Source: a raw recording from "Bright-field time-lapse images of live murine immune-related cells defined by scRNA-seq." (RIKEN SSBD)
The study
The depositors filmed single live mouse cells in bright field, isolated them with an automated cell picker, and used single-cell RNA sequencing to give each cell its type. One set covers three cell lines (T cell, leukemia, hematopoietic progenitor); another covers primary blood CD4+ T, CD8+ T and B cells.

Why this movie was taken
It is one of many recordings made to pair the live images of individual cells with their sequencing-defined types; it was not chosen for a particular event. This cell was assigned to the T cell line; the three lines were apparently imaged as a mixture (inferred from the file name). No treatment or control is recorded; medium, temperature and substrate are unknown. Greyscale transmitted light, 20x objective, one focal plane, no reporter: brightness is optical contrast and depends on focus. 30 frames, 1 min apart, 0 to 29 min, in a 32 x 32 µm crop. The crop appears to be re-centred on the cell each frame (inferred), so travel across the dish cannot be read. Frames were enlarged 4x (0.08 µm per pixel as shown; original 0.32 µm), with fixed contrast and no frames dropped or averaged.

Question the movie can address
What do the outline, size, surface and internal texture of this cell look like over 29 min, and do they change?

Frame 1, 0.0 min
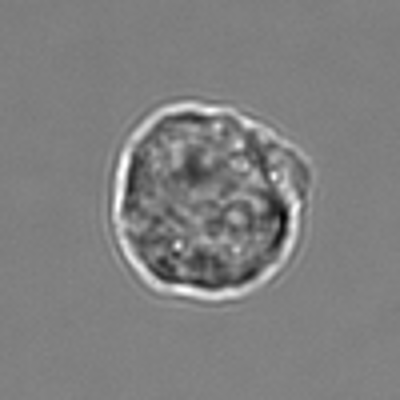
This is a single mouse T-lineage cell from a cultured line, typed by sequencing after filming. A cell like this lives in suspension. Its actin-myosin cortex, pressed against the plasma membrane, balances internal pressure and keeps it nearly round. In lymphocytes generally, local actin assembly pushes out ruffles or lamellae, whereas local weakening of the cortex or its membrane attachment lets pressure inflate a bleb. With no stimulus recorded, the movie probes how much the cell remodels its surface and interior unprompted over half an hour.

The cell now looks intact and mostly rounded, about 15 µm across, larger than a typical resting blood lymphocyte and in keeping with a growing, cycling line. Its symmetry is broken on one flank by a low, pale protrusion. A dark line continues the body's contour beneath it, as if the cortex still lay at its base, which would suit a bleb. A small refractile granule sits in the protrusion near that line, so cytoplasm has probably entered; a thin actin-driven lamella is equally possible from one frame. Inside, bright granules are probably vesicles or lipid droplets, and a ring-like body could be a nucleolus or a vacuole. The nuclear boundary cannot be traced with confidence, so cell-cycle stage remains open.

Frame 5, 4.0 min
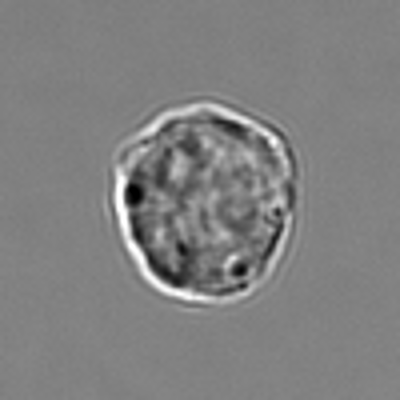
The cell is remodelling its surface continuously, raising and withdrawing protrusions at different sites without any lasting change in size (about 15 to 17 µm across). The original bulge became a granule-filled, blunt-pointed lobe at 1 min, and the dark line at its base no longer crossed it cleanly. By 2 min the lobe was gone, leaving a shallow notch on that side. A pale cap containing small granules then stood on a neighbouring arc at 3 min, and by 4 min it had given way to low, pale protrusions on both shoulders.

Turnover this fast suits blebs, which in many cells swell in 10 to 30 s and are pulled back over 1 to 2 min as actin and myosin rebuild under the membrane (PMC4632591). In cytotoxic T cells depleted of Arp3, blebs rise in about 19 s and retract in about 32 s, whereas control cells made lamellipodia and no blebs (PMC7028084). A whole bleb could therefore come and go between frames here, and the pointed lobe keeps actin-driven protrusion possible. Rolling of this suspended cell could also shift the apparent sites.

Two dense round bodies now lie near the periphery. One sits where a blurred dark patch lay at 3 min, so it has probably come to a different focal height; new formation cannot be inferred.

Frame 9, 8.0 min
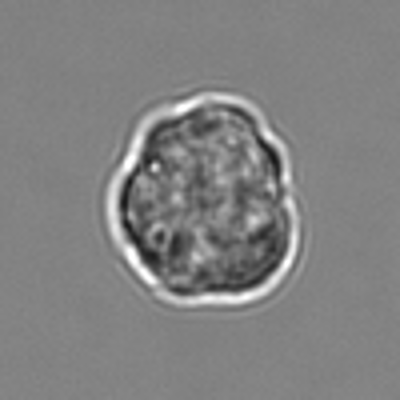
The cell goes on cycling its surface locally, but it now bends the body contour itself. At 5 min it pushed out a faint, granular bulge on one flank. The bulge still held granules at 6 min, when the opposite side came to a point, and both were gone by 7 min. Granules in the bulge mean cytoplasm had entered it, which suits a bleb being filled and then withdrawn, though a thin ruffle tilted out of focus could look similar.

By 8 min the cell has broad lobes separated by shallow indentations, and the dark contour follows each lobe rather than crossing its base. Uneven cortical contraction is the likely cause. The indentations are too shallow and brief to read as a cleavage furrow, and size is essentially unchanged.

A peripheral granule that was dark at 5 min is probably the bright one at 7 and 8 min, supporting a focus change as the cell shifts or rolls. The ring-edged bodies cannot be followed reliably between frames.

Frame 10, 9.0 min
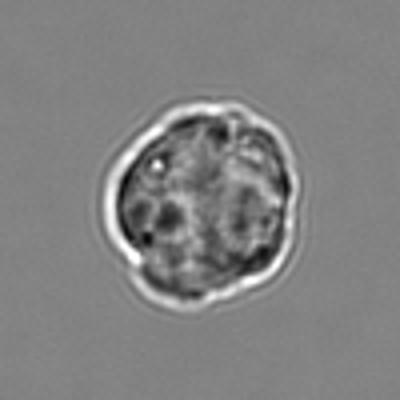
The cell has partly evened out its contour within a minute: the dents that set off the upper lobe at 8 min are shallower, so those bends were at least partly reversible. A transient imbalance in cortical tension that is now easing would explain this. It has not stopped remodelling or become round: a low, rounded bulge now meets the body at a sharp step on the lower flank, and a narrow cleft near the upper shoulder sets off a small lobe holding refractile granules. The bulge suits a bleb, and the cleft could be a membrane fold between contracting patches. Overall size is about the same.

The interior looks coarser, with dark, pale-rimmed bodies roughly 2 to 3 µm across on both sides of a smoother centre. They could be nucleoli, vacuoles or deep nuclear folds seen at a new focal height. The bright peripheral granule has barely moved, which argues against a large turn, but the rest of the interior no longer matches the previous minute, so a tilt, vertical shift or real organelle movement has probably changed the section in view. Neither division nor vacuole growth can be inferred.

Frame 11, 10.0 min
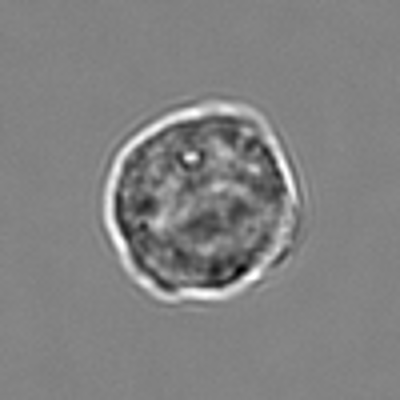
The cell has withdrawn the low bulge and closed the upper cleft within a minute, while starting new protrusions elsewhere. Its contour is smoother, with a small step left on the lower side, but a blunt shoulder now stands out by nearly 1 µm on the upper right, above a flattened flank. A thin, pale, granule-free rim also lies outside the body on the lower flank opposite the lost bulge. An early bleb would look like this, before granular cytoplasm enters, but so would a thin actin-driven lamella. Diameter stays near 16 µm, so the surface is being reshaped without evident swelling or shrinkage.

Inside, the largest dark body has faded and the texture is finer, which makes progressive vacuole growth unlikely and suits a shift in focal height. If the bright granule is the same one, it has moved about 3 µm inward and along the upper arc, while small dark bodies on the left barely shifted. Rigid in-plane rotation would not do this; a tilt of the cell, cytoplasmic flow or motor-driven transport could. A pale central arc might be nuclear edge, but it is incomplete.

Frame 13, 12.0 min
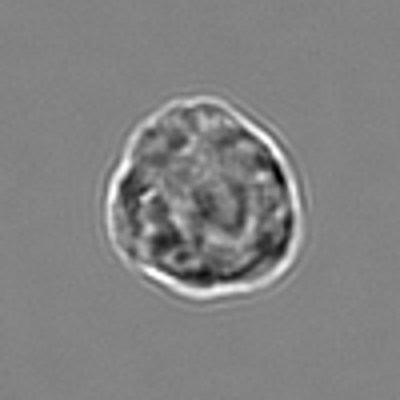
The cell pushed out its best-defined protrusion so far and took most of it back within about a minute, while its body turned. At 11 min the upper-right shoulder had become a rounded lobe about 7 µm across its base, set off by a notch on one side and filled with granular cytoplasm. By 12 min only a low cap remained, still bordered by a shallow notch. The smooth dome and granular filling favour a bleb: pressure-driven outflow, then retraction, probably by a rebuilt actin-myosin cortex. At this size it is wider than the roughly 3 µm blebs measured in Arp3-depleted cytotoxic T cells (PMC7028084). The earlier thin rim had vanished by 11 min. A pale crescent now lies outside a dark line on the lower flank, perhaps another bleb over its old cortex.

Between 11 and 12 min the internal pattern as a whole turned about 40° counterclockwise, carrying the upper-left granule about 3 µm down the left side and a pale line from the lower right up beside the centre. A turn of the whole cell is the simplest cause, because separate organelle transport would not move these parts together. The pale line now forms one arm of a U-shaped border around a smoother central patch, possibly a nuclear fold or nucleolus.

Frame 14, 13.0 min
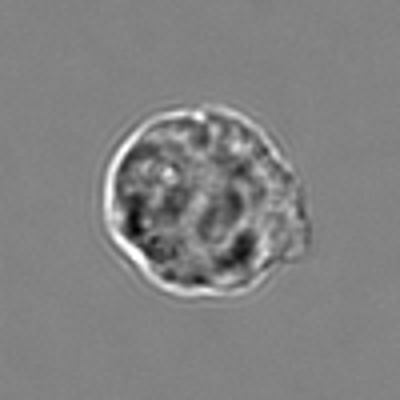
The cell has shifted its protrusive activity to the right flank, pushing out a broad protrusion about 8 to 9 µm along its base and up to 3 µm high, while withdrawing nearly all of the upper cap. Unlike the domed lobe at 11 min, this one has an angular lower corner that meets the body at a sharp step. Its thin, dark edge lacks the bright rim of the rest of the cell, so it is probably thinner or at another height. That shape favours an actin-driven lamella or ruffle, although its fine granular filling would also suit a bleb seen obliquely. The cell may therefore use both kinds of protrusion.

The lower crescent has gone, as a retracting bleb's would, but focus could also hide it. A pale-bordered central patch is again visible, narrower than before, which would suit a real nuclear fold or nucleolus. The match is uncertain, however, because the interior as a whole no longer follows the 12 min pattern by a simple turn. The bright granule, if the same one, lies about 2.5 µm farther inward; with the cell free to turn and tilt, this is no evidence for transport.

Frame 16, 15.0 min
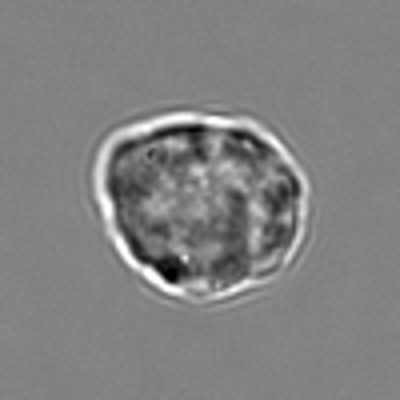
The cell pulled the broad right-flank protrusion back within a minute, then raised and withdrew a much smaller one elsewhere. At 14 min the right contour was smooth, while a narrow knob about 2 to 3 µm wide stood on the upper pole between flattened stretches of surface. The internal pattern had turned by only about 15° since 13 min, so the right-flank protrusion was truly withdrawn and not merely rolled out of view. By 15 min the knob had gone. Local outward pressure followed by cortical contraction would explain it, though a short actin-driven ruffle is possible. The body was slightly elongated at both 14 and 15 min, now about 17 by 15 µm with a broad left shoulder; uneven cortical tension or tilt could cause that without growth. A pale cap on the lower pole and a double contour beside it may be new blebs.

At 14 min the centre held two smooth patches side by side between pale lines, as a lobed or folded nucleus might appear, but by 15 min they were no longer recognisable. The upper bright granule may now be dark and a lower dark one bright. If these matches hold, opposite contrast changes favour tilt or separate organelle movement over a uniform focus shift. The thick dark patch beside the lower-left edge therefore cannot be called a new organelle.

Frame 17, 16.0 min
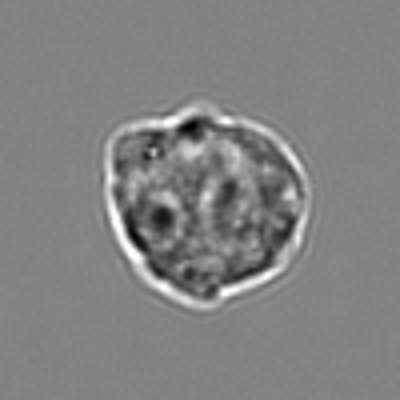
The cell has raised another small bulge on its upper pole, about 3 to 4 µm wide and roughly 1 µm high, near where the knob stood at 14 min. The cortex there may stay weak after each retraction, though tilt prevents confirming that the site is the same. A dark patch sits at its base, and from one frame a bleb or a short ruffle is possible. The lower pole now holds granular cytoplasm where the pale cap lay, as a filling bleb would, and a narrow cleft bounds it on one side. The cell measures about 17 by 16 µm, so much of its elongation has eased without clear growth, but the left shoulder still stands out by more than 1 µm.

The upper-left granule has turned bright almost in place, while the lower one may have darkened, again favouring tilt or separate vertical movements. The thick dark patch near the lower-left edge is gone, so it was probably not a lasting organelle. A dark, pale-ringed body about 2 µm wide and an elongated, pale-bordered central patch are now distinct. Either could be a nucleolus, nuclear fold or vacuole, and the central one may be an earlier pale-bordered patch back in focus.

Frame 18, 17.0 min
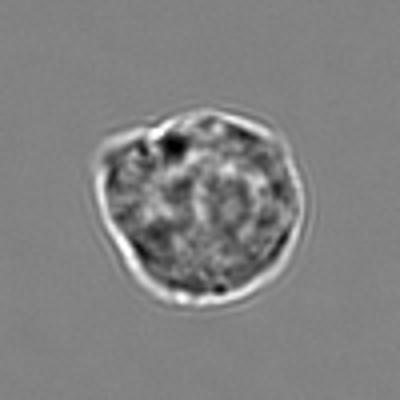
The cell has lost the narrow upper bulge within the minute, and a broad, low dome about 10 µm along its base now spans the upper pole. Pressure may have spread along a weakened stretch of cortex, but retraction beside a new swelling would look the same. The dome meets the left shoulder at a sharp step. That shoulder has stood out by more than 1 µm since 15 min, so it has outlasted most earlier protrusions, and it now ends in a blunt, faint-edged corner that could be a thin lamella or a bleb. The lower cleft has closed and that pole is rounder, so opposite ends are reshaping together with little size change.

The dark patch has darkened and shifted about 2 µm inward and left, staying near the protrusion's left base. That suits a surface fold, though a moving out-of-focus droplet is possible. The pale-ringed body has blurred, and the central patch now has a broader, incomplete pale border; it may be a nucleolus or nuclear fold seen at another height. Neither shows real organelle growth or loss.

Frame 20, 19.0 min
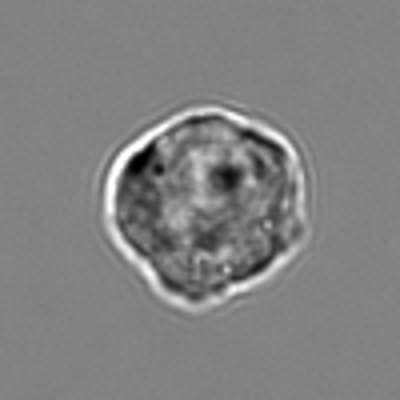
The cell has retracted the faint-edged left shoulder and moved its reshaping to the lower and right sides. By 18 min the step beside that shoulder had smoothed away and its edge had drawn in by about 1 µm. The compact dark patch was replaced by a dark wedge about 2.5 µm away under the upper-left rim, next to a small dark granule. A fold flattening against the edge would do this, but a dense body moving there, or a change of focus, is equally possible. An angular corner then stood on the lower-right flank beneath a shallow dent. It persists at 19 min, thin-edged, about 1.5 µm further up the flank, so it survived at least a minute. A small lamella fits this best, though a bleb is possible. The lower pole has become a blunt lobe between two shallow indentations, with the dark contour following it. Uneven cortical contraction is likely, and the cell is still about 16 µm across.

The central pale-bordered patch was clearest at 18 min, about 4 by 6 µm, large for a nucleolus, so a nuclear lobe or fold is likelier. By 19 min a dark body about 2 µm wide occupies its upper part while another lower down has faded. Both changes could be focus or tilt, as could the thickening of the upper-left wedge.

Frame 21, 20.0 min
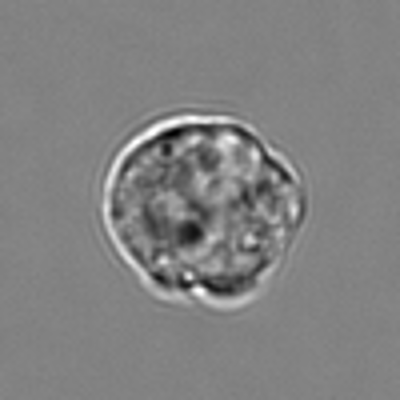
The cell has rounded its upper contour and shifted its reshaping to the right and lower sides, again within a minute. The right flank now bulges beyond a sharp step, with a thin edge and granules inside, so a bleb or lamella is possible. The angular lower-right corner has gone, having lasted only a minute or two. At the lower pole, a narrow cleft with a bright spot separates two pale-rimmed swellings over dark lines. They resemble small blebs on either side of a fold, and the cleft is too local to suggest division. The cell remains about 15 to 16 µm across.

Inside, the upper dark body has faded as a lower one sharpened near the patch I called faded, so both probably persist and tilt is exchanging them in focus. They could be nucleoli, vacuoles or nuclear folds. Three peripheral granules appear 2 to 3 µm farther clockwise, but similar granules lie close together and the interior as a whole does not follow a simple turn. A tilt or roll that brings a different section into view is therefore likelier than plain in-plane rotation. The dark upper-left wedge has thinned, so it was probably not a stable structure.

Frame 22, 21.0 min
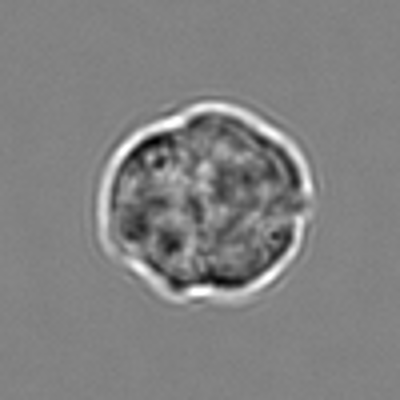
The cell has raised a broad, low dome over its upper-right side while smoothing its lower pole, again within a minute and with little size change (roughly 16 to 17 by 15 to 16 µm). The dome spans about 12 µm from a sharp step on the upper contour to a narrow break in the right rim. A fine line runs roughly parallel inside part of its edge, as the old cortex would beneath a wide bleb, though a diffraction fringe or overlapping fold could look the same. The left flank also swelled outward by up to about 1 µm and ends below in a small step, so the cell is yielding on two sides at once. The thin-edged right bulge has been replaced by two firmer contours meeting at the rim break, probably a membrane fold. The lower cleft has flattened into a shallow notch, consistent with its two small swellings being withdrawn.

Inside, the large dark body has faded and lies about 2 µm farther toward the lower left, while the upper-left granule, if the same one, moved about 1 µm the opposite way around the cell. No single in-plane turn accounts for both, so tilt or separate movement is likelier. The upper-left wedge has thickened again, so it may be a recurrent fold or focus effect.

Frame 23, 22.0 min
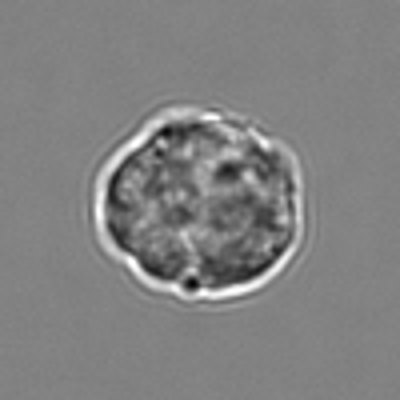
The cell has withdrawn most of the broad upper-right dome within a minute, drawing its edge in by about 1 µm and leaving a broken contour of short, bright segments. Contraction of a rebuilt cortex under a bleb would do this, and the breaks may be membrane folds left by the shrinking surface. Meanwhile, the cell raised a low cap on the upper left and replaced the right-flank cleft with a thin-edged bulge over an inner dark line. That double contour suits a new bleb over old cortex, though a lamella is possible. Size is essentially unchanged.

A dark, pale-ringed body about 1.4 µm wide now sits where the lower notch was, with a pale streak running about 3 µm inward. It may be a droplet, a vesicle or a deepened membrane fold; uptake cannot be inferred from one frame. The upper-left granule barely moved, whereas the lower-left dark body faded and another sharpened toward the upper right, so a tilt or focus change is likelier than in-plane rotation.

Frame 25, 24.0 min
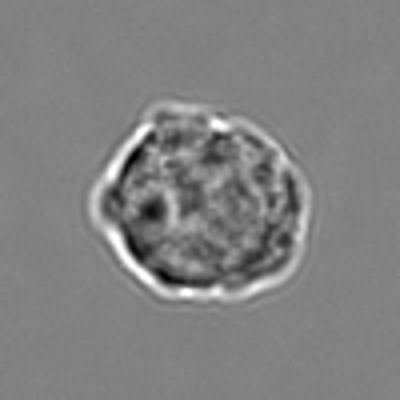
The cell built its upper-left cap into a distinct protrusion over two minutes instead of withdrawing it within one. The cap gained a step on one side by 23 min, and by 24 min it was flat-topped, thin-edged and about 5 µm wide, standing between two firm shoulders. Granules fill it and no dark line crosses its base, as in a bleb already entered by cytoplasm, though an obliquely seen ruffle remains possible. The left rim was interrupted at 23 min where a bulge about 4 µm wide now stands. Loss of local cortical support would explain that sequence. The right side, smooth at 23 min, regained a double contour, so pressure may be escaping at several weak sites without clear growth.

The lower dark body shifted slightly and faded by 23 min, then vanished with its streak, favouring a transient fold or focus change over uptake. Another dark body, on the left, persisted from 23 to 24 min and broadened to about 2 µm beside a pale arc. It may be a nucleolus, vacuole or nuclear fold; focus could explain the broadening.

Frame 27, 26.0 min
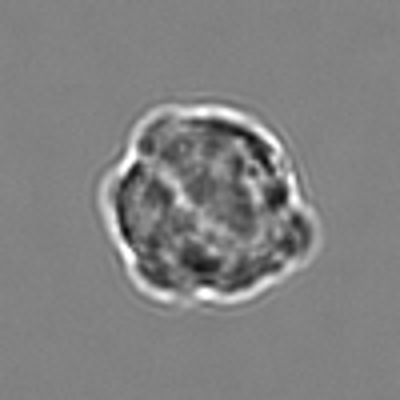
The cell is keeping one protrusive site active for longer than usual while it builds another. The upper-left cap narrowed from about 5 to 4 µm and looked paler above a dark basal band at 25 min, then became a firm-edged shoulder holding a dark granule by 26 min. The internal pattern hardly turned over these two minutes, so the cap probably stayed on the same patch of surface. Partial retraction and refilling of a bleb would fit, although a small tilt could alter its profile.

On the right, a thin rim lay outside a sharply inward-bent contour at 25 min, as a bleb would over its old cortex, and had largely drawn in by 26 min. The broad swelling below it meanwhile became a granular lobe about 5 µm wide behind a cleft. The lower pole regained a notch, but overall size barely changed, so uneven cortical contraction is likelier than growth or division.

The left dark body was still present at 25 min and weaker at 26 min, shifting by only about 1 µm each minute, while others became distinct at the right and lower pole. It therefore probably persists and is moving in and out of focus. A new diagonal pale streak crosses the centre; it could be a nuclear fold, but its sudden appearance does not show nuclear splitting.

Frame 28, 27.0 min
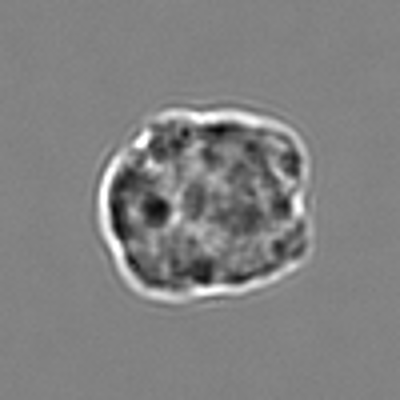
The cell has moved its outward pressure to the upper-right flank, pushing that edge out by up to nearly 2 µm in a minute while drawing in its upper-left shoulder. The new swelling holds a dark granule, and a curved pale line runs inside it near the former contour. This suits a bleb filling over remnants of its old cortex, though a folded lamella could look similar. A sharp dent separates it from the lower-right lobe, which persists with a thinner, fainter edge, so it may be retracting or tilting. The left flank is smooth again and the lower notch has nearly closed. With size still about 18 by 16 µm including the swelling, local cortical remodelling remains likelier than growth or division.

Inside, the dark body about 2 µm wide on the left is sharp again, within about 1 µm of where it lay weakly at 26 min, so it is most likely one lasting structure. The right and lower dark bodies stayed nearly in place, arguing against in-plane rotation. The diagonal streak has broken up, weakening my suggestion of a nuclear fold.

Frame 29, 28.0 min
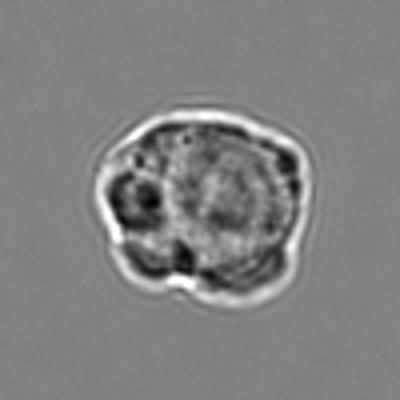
The cell has reopened the lower cleft within a minute and pushed out the surface beside it, while smoothing the right-flank dent and upper-left shoulder. The lower-right edge advanced by a little over 1 µm into a rounded lobe about 8 µm wide, with fine lines running roughly parallel inside it. Remnants of old cortex under a bleb would look like this, as would membrane folds or diffraction fringes. A second lobe lies on the other side of the cleft, and shallow dents on both flanks set the pair off from the rest of the body. A band of stronger cortical contraction between swelling patches could do this. The dents are too shallow, and the cleft lies in the wrong place, for a cleavage furrow, and overall size is similar, so division is not indicated. A dark wedge about 2 by 3 µm points inward from the cleft, close to the lower dark body I had been treating as internal; that body may instead have been part of a recurring fold.

On the left flank, the dark body persists close to its previous position, now in a darker pocket behind a pale arc. Incomplete pale arcs also enclose a roughly 9 to 10 µm central-right region. They are the most plausible nuclear boundary so far, though focus could have revealed them.

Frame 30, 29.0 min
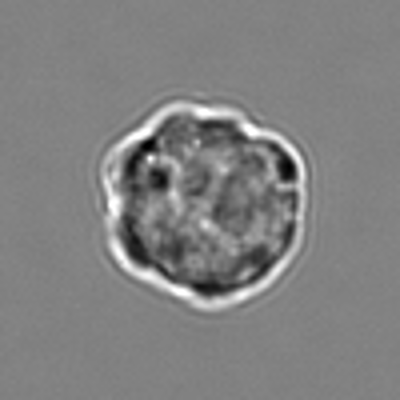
The cell has closed the lower cleft and flattened the lower lobes within a minute, spreading its reshaping into several shallow lobes around the circumference. A granular dome now rises about 1 µm on the upper pole, a firm-edged lobe stands on the upper right, and the left flank has a thin-edged bulge over a dark inner contour, as a bleb over old cortex would. Patchy cortical contraction, with blebbing between the tighter patches, is likely. The dark wedge vanished with the cleft, supporting a membrane fold, though a blurred patch nearby leaves an internal body possible.

The internal pattern turned clockwise by roughly 10°. Two upper granules, if matched correctly, shifted about 1 µm that way and changed from dark to bright, so a small tilt or focal change probably went with the turn. The left dark body, now nearly 2 µm higher, moved in the same direction, and its surrounding pocket is gone. The right-hand arcs are no longer traceable, weakening my proposed nuclear boundary.

At about 16 to 17 µm both ways, the cell ends the recording slightly larger at most than at its start, still remodelling, without visible division or sustained polarity.

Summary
This T-lineage cell keeps a nearly round body by balancing internal pressure against a contractile actin-myosin cortex. Throughout the recording it disturbed and restored that balance locally. It began with a pale protrusion on one flank (0 min), which had gone by 2 min. Broad lobes bent the contour at 8 min, eased by 9 min and had smoothed further by 10 min. A granule-filled dome rose at 11 min and had mostly retracted by 12 min, as the cell turned about 40° in the plane. An angular, thin-edged protrusion stood on the right flank at 13 min and was withdrawn by 14 min. A left shoulder lasted from 15 to 17 min, and further corners and clefts followed to 21 min. An upper-left site stayed active from 22 to 26 min and a lower-right lobe from 25 to 27 min; shallow lobes surrounded the cell at 29 min. Domes over dark inner lines suit blebs, in which pressure lifts membrane off the cortex before actin and myosin, known from other cells, rebuild and retract it. Thin angular edges suit actin-driven lamellae. Neither mechanism was visible directly. The cell neither divided nor kept a stable front.

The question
The movie answers this partly. Outline and surface are clear: the cell stays intact and roundish while protrusions and notches change almost every minute (0, 8, 11 to 13, 17, 24, 29 min). Size changes little, from about 16 µm to about 16 to 17 µm; protrusions, tilt and focus could account for the difference, so growth is not shown. The interior stays granular, with bright and dark bodies and a recurring pale-bordered central patch (12 to 14, 17, 18 min). Its pattern can be followed clearly only from 11 to 12, 13 to 14 and 24 to 29 min; between most other frames it changes too much to match, as tilt or rolling would cause. A single focal plane cannot separate these from organelle movement. Nuclear outline and cell-cycle stage remain unresolved. Other cells of this line filmed the same way differ among themselves: one raises similar brief bulges, another has a smoother, bean-shaped outline. One cell cannot show what distinguishes its type.

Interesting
1. The cell protruded repeatedly around its upper pole (11, 14, 16, 17, 24, 29 min), but this need not be one weak patch of cortex. Its interior turned about 40° from 11 to 12 min, so the surface facing up changed. From 24 to 29 min it turned by only about 12° a minute or less, so late sites can be compared better. I am confident of the turn, but not of a weak patch. Imaging labelled actin, myosin and ezrin in three dimensions, with surface beads to track rotation, would test it.

2. Many protrusions lasted one or two minutes, but the left shoulder (15 to 17 min), upper-left site (22 to 26 min) and lower-right lobe (25 to 27 min) lasted longer. Blebs in Arp3-depleted cytotoxic T cells complete a cycle in under a minute and are about 3 µm wide, while control cells made lamellipodia and no blebs (PMC7028084). Long-lived sites may therefore be repeated blebs, stabilised blebs or actin-driven protrusions. I am confident that lifetimes differed, but not about mechanism, and faster events are missed. Imaging every second with membrane and actin labels, with and without inhibitors of myosin II or Arp2/3, would separate them.

3. A dark body up to about 2 µm wide stayed on the left in every frame from 23 to 29 min, weakest at 26 min and moving by less than 2 µm a minute. It is probably one lasting structure: a nucleolus, vacuole or nuclear fold. Its continuity is fairly secure, its identity unknown. DNA, nucleolar and lysosomal dyes in focal stacks would decide.

